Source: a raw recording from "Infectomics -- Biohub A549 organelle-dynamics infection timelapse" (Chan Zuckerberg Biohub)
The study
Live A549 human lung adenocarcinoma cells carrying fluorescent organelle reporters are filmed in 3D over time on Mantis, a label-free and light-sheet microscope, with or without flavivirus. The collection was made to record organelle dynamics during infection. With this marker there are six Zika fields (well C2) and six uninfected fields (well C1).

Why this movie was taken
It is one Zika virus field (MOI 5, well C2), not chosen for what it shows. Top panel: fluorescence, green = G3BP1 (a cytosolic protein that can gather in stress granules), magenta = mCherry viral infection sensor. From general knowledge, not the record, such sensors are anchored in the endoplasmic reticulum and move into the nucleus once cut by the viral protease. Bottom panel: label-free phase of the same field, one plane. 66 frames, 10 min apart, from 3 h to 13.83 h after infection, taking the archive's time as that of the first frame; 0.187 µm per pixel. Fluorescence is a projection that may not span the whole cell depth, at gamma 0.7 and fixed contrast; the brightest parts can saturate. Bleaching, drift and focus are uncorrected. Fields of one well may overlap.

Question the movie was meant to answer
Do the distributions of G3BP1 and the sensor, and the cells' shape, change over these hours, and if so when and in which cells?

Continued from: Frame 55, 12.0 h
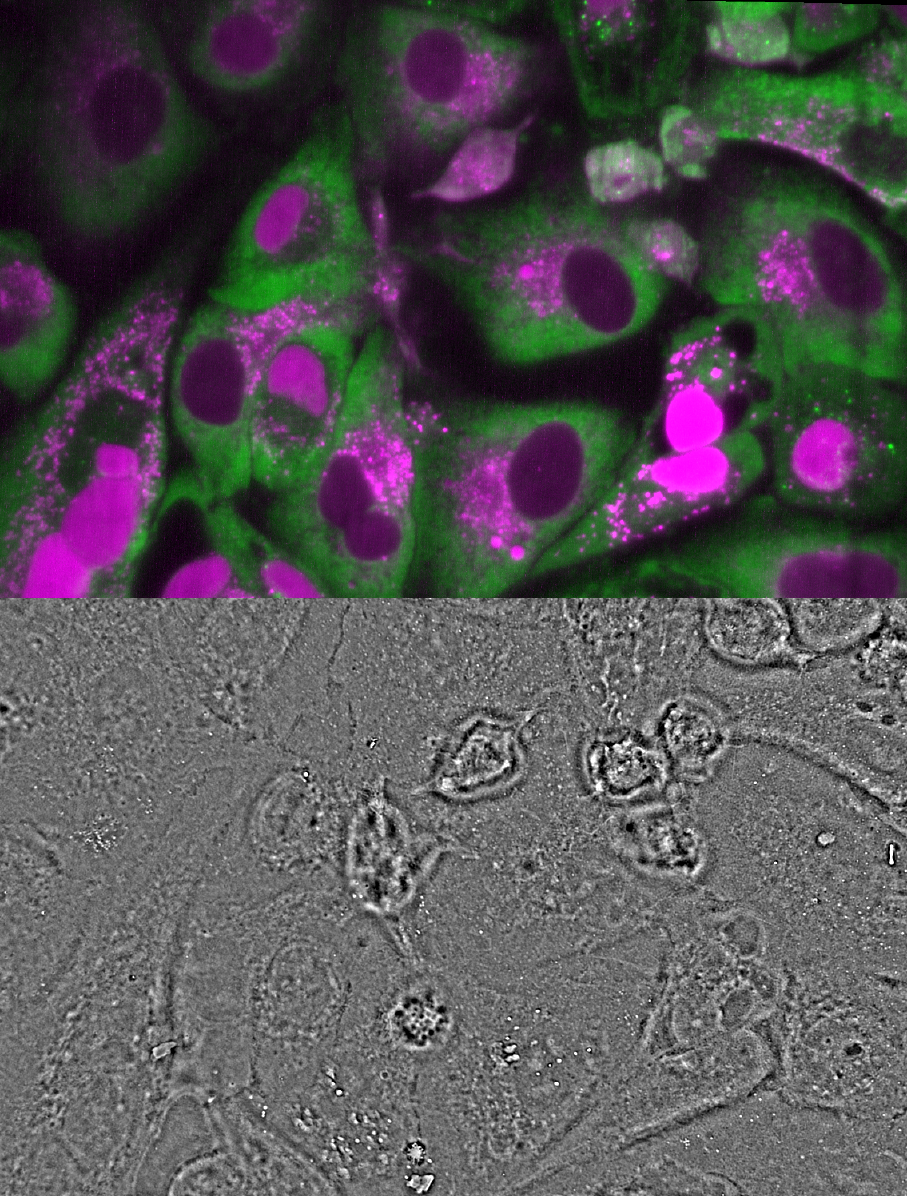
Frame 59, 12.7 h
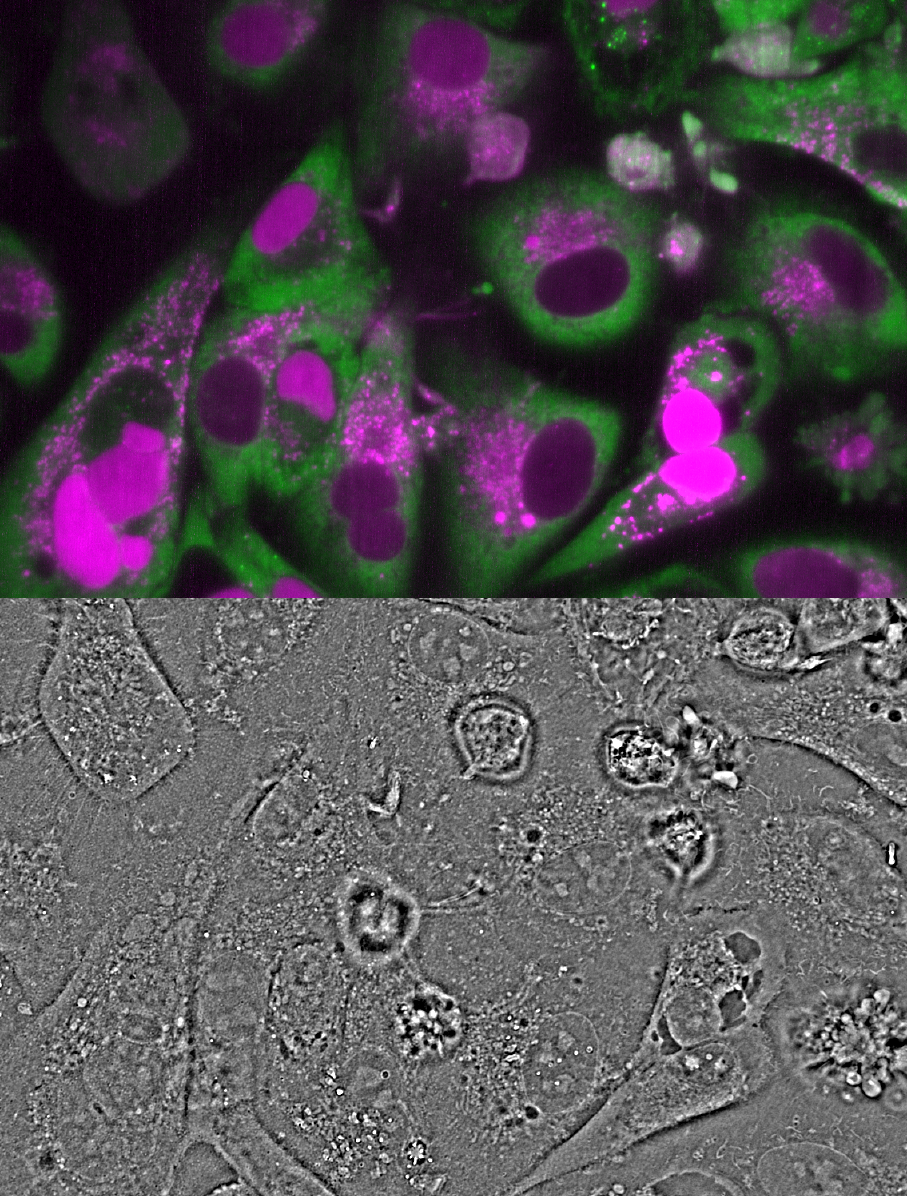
The undivided, high-nuclear-sensor cell at the right edge, next to the sensor-bright sisters, now dies. It is still spread with an intact nucleus at 12.5 h, and by 12.7 h it is a burst of blebs around a shrunken nucleus, which fits apoptosis. Its large spaces of 9.2-10.2 h had receded long before, leaving a few small G3BP1 foci, so it outlived vacuolation by hours and then died without a second swelling. The sisters survive, with vacuoles little changed. The lower-left cell also persists although its bright nucleus is lobed beside a large G3BP1-poor space.

Nuclear sensor in the two low-sensor sisters at the top has about doubled since 11.2 h, in cells that last divided at 8.7 h. Late protease activity would fit, perhaps after delayed or secondary infection.

The dark-nucleus cell at the upper left probably enters mitosis. Between 12.5 and 12.7 h it contracts, leaves retraction fibres and loses its nuclear outline, without blebbing; cleavage has not yet been seen. The dark-nucleus cell above the high-sensor sisters rounds its outline as its nucleus turns, but that nucleus stays intact and dark.

Older corpses shrink further, and one breaks into G3BP1-containing fragments. A cell at the top edge keeps scattered G3BP1 foci, possibly stress granules.

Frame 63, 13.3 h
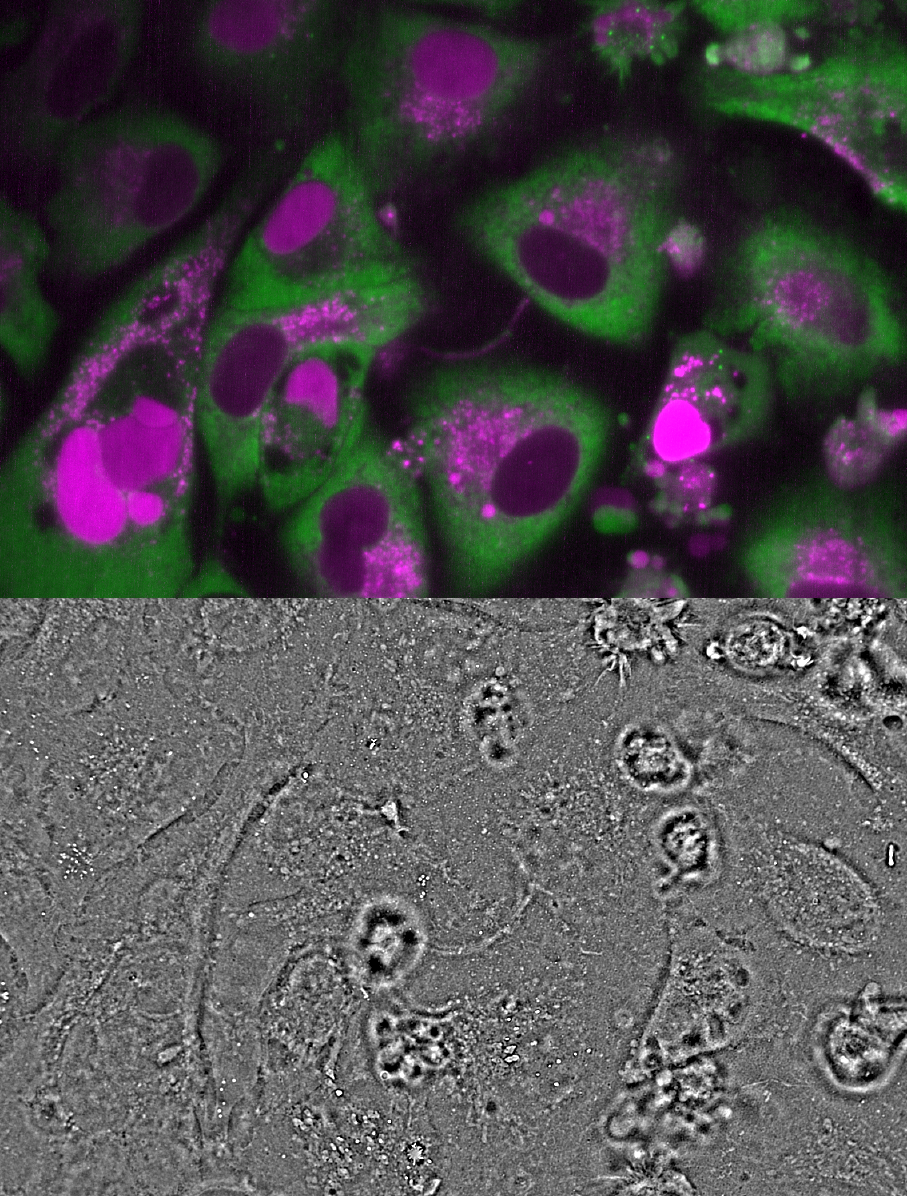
The lower high-sensor sister now dies abruptly, probably by apoptosis. She is still spread with an intact, bright nucleus at 13.2 h, but by 13.3 h she is a scatter of blebs and that nucleus is gone. The remaining sensor is far dimmer, so soluble mCherry may have dispersed or leaked out. Her sister survives with vacuoles and tiny G3BP1 foci. A cell at the bottom edge just beyond her has rounded up and blebbed by 13.2 h. The long-vacuolated top-edge cell with scattered G3BP1 foci contracts by 13.2 h and blebs by 13.3 h, so granules again precede death.

Older corpses probably enter secondary necrosis. One loses its fluorescence by 12.8 h although its body persists in phase; another forms swollen, pale blebs and fades by 13.3 h, consistent with membranes leaking soluble proteins.

The upper-left dark-nucleus cell did divide: two daughters are apparent by 12.8 h and later have smooth, dark nuclei. The dark-nucleus cell above the high-sensor sisters spreads again undivided. Meanwhile, the bright-nucleus cell at the lower left gains more G3BP1-free spaces, so injury still tracks nuclear sensor.

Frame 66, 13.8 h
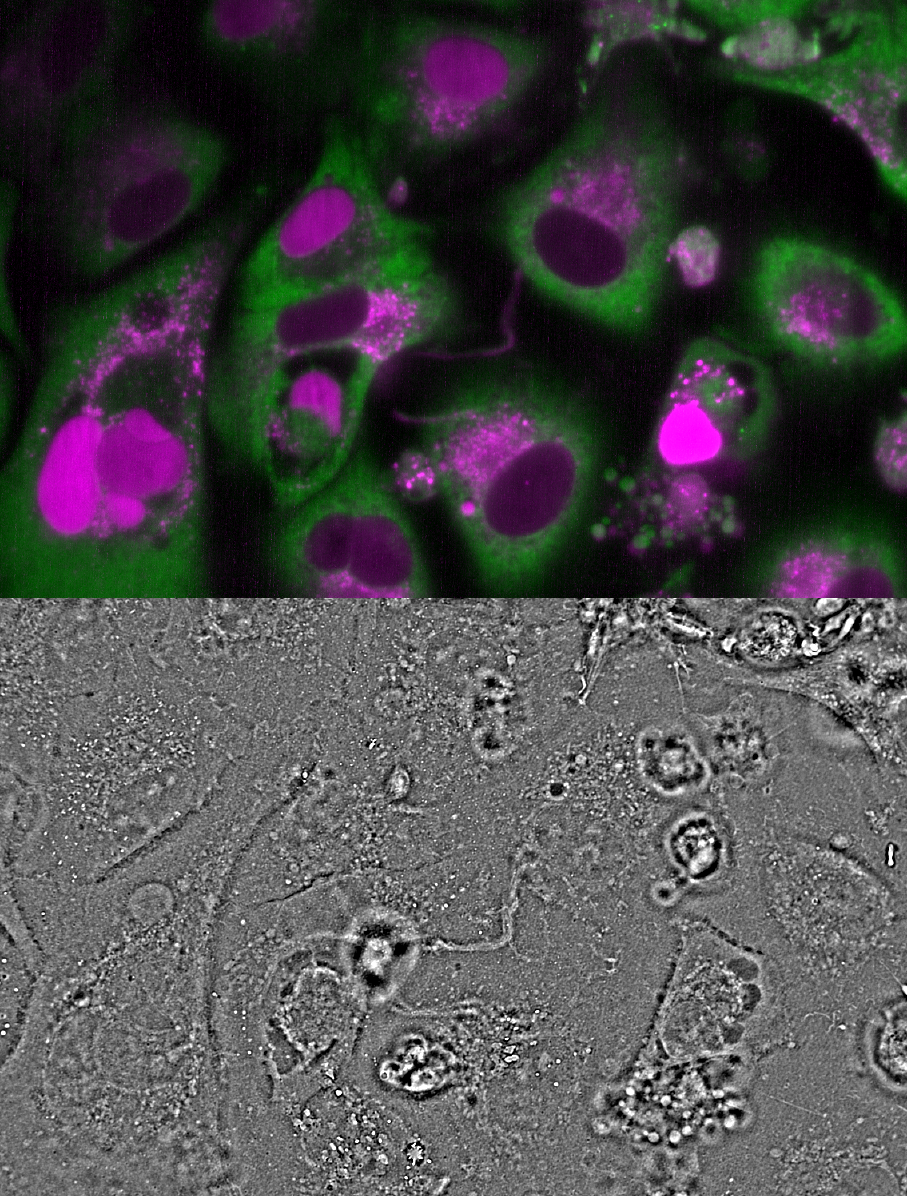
The lower high-sensor sister passes from large blebs into many small, probably apoptotic, bodies. Large G3BP1-rich blebs persist at 13.5 h, but by 13.7 h a cluster of small bodies surrounds a dim sensor remnant. Most still hold G3BP1, so their membranes are probably intact. The top-edge corpse loses its blebs and dims into angular strands, repeating the earlier bleb-then-shrink sequence. The upper sister survives, still bright and vacuolated.

In the central-left pair, the dark nucleus turns to lie over its bright-nucleus neighbour by 13.5 h, and G3BP1-free crescents outline that neighbour's compact body. This could be vacuolation, or one cell enclosing another; the frames cannot decide.

No new death or division appears, nor a new granule-filled cell. The low-sensor cell at the top centre ends with a nucleus more than twice as bright as at 11.2 h, whereas the vacuolated cell's daughters are still dark, so cells are committing at very different times. Over the movie, nearly all cells seen to die had bright nuclear sensor, while dark-nucleus cells kept dividing. G3BP1 granules appeared in a minority, sometimes well before death and sometimes fading. Uninfected fields of the same experiment kept dim nuclei and showed no such vacuolation or wave of death, so Zika is the likely cause.

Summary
Zika makes its proteins at the ER as a polyprotein. If the sensor works as expected, viral protease cuts it and mCherry enters the nucleus. G3BP1 condenses when translation initiation stalls.

Until about 8 h, migration and division dominated shape change. G3BP1 stayed mostly diffuse, apart from one cell with granules at 6.7-6.8 h. Nuclear sensor rose cell by cell: in the high-sensor sisters before 6.5 h, when they saturated; in an undivided neighbour from about 6.3 h, roughly 2.5-fold by 7.8 h; in both central daughters by 8.8 h; and in two sisters at the top only after 11.2 h. Granules returned in two cells at 8.3-8.7 h, while spaces empty of both markers opened in bright-nucleus cells. Collapse and blebbing, probably apoptosis, followed from 9.3 h and recurred to 13.3 h. Some corpses later faded, suggesting leaky membranes. Many dark-nucleus cells stayed spread and some divided, the last around 12.7 h.

Granules, vacuoles and death therefore look like separable responses rather than a fixed sequence. The labelled hours are doubtful. Whole mitoses fit between frames, in uninfected cells too, and those cultures roughly double in the labelled 11 h. Published Zika-infected A549 cells show limited death until 48 h (PMC6912272). The real interval is probably longer than 10 min.

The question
Yes, in some cells. G3BP1 granules appear in a minority (6.7, 8.3-8.8 and 9.5 h; remaining foci at 11.2 h), in line with the 1-25% of Zika-infected Huh7 cells reported elsewhere (PMC6613768). Nuclear sensor rises selectively from about 6 h. Vacuolation and death then concentrate in bright-nucleus cells, as at 11.2 and 13.8 h, while dark-nucleus neighbours remain spread. Three uninfected fields keep dim nuclei and divide, without such vacuoles, granule-filled cells or a wave of death; another infected field shows bright nuclei, granules and death again.

The undivided cell rules out mitosis as the general cause of nuclear brightening, and a similar dengue sensor enters nuclei only in infected cells (PMC9640912). Cleavage is thus likely but not proven, since no viral marker was imaged. Small sensor steps at 5.3, 8.3 and 13.5 h occur in uninfected fields too and are artefacts. Thin, vacuolated cytoplasm complicates reading G3BP1 loss.

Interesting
1. Sister cells often share fates. The central sisters died together by 11.2 h; the pair above the high-sensor sisters died at 10.2 and 11.2 h; the top sisters brightened together after 11.2 h; the original vacuolated cell's daughters both stayed dark and alive. Inherited infection or host state could explain this. Moderate confidence. Test: track lineages, compare sisters with unrelated neighbours, and stain viral RNA at the end.

2. Vacuolation is neither necessary for death nor irreversible. One central cell died without obvious vacuoles; the cell at the right edge was ringed by spaces at 9.2-10.2 h, lost them, and died only at 12.7 h; the upper high-sensor sister remains alive and vacuolated at 13.8 h. Swelling and apoptosis may be separate outcomes. Moderate confidence; vacuole origin is unknown. Test: ER-membrane and fluid-uptake markers, a caspase reporter, and caspase inhibition.

3. At 13.8 h, lower-left nuclear bodies differ in sensor brightness within what looks like one cell, and a neighbouring pair may include an enclosed cell. Fusion, failed cytokinesis, engulfment or simple overlap could explain these. Low confidence. Test: full-depth imaging with membrane and DNA markers, plus backward tracking.

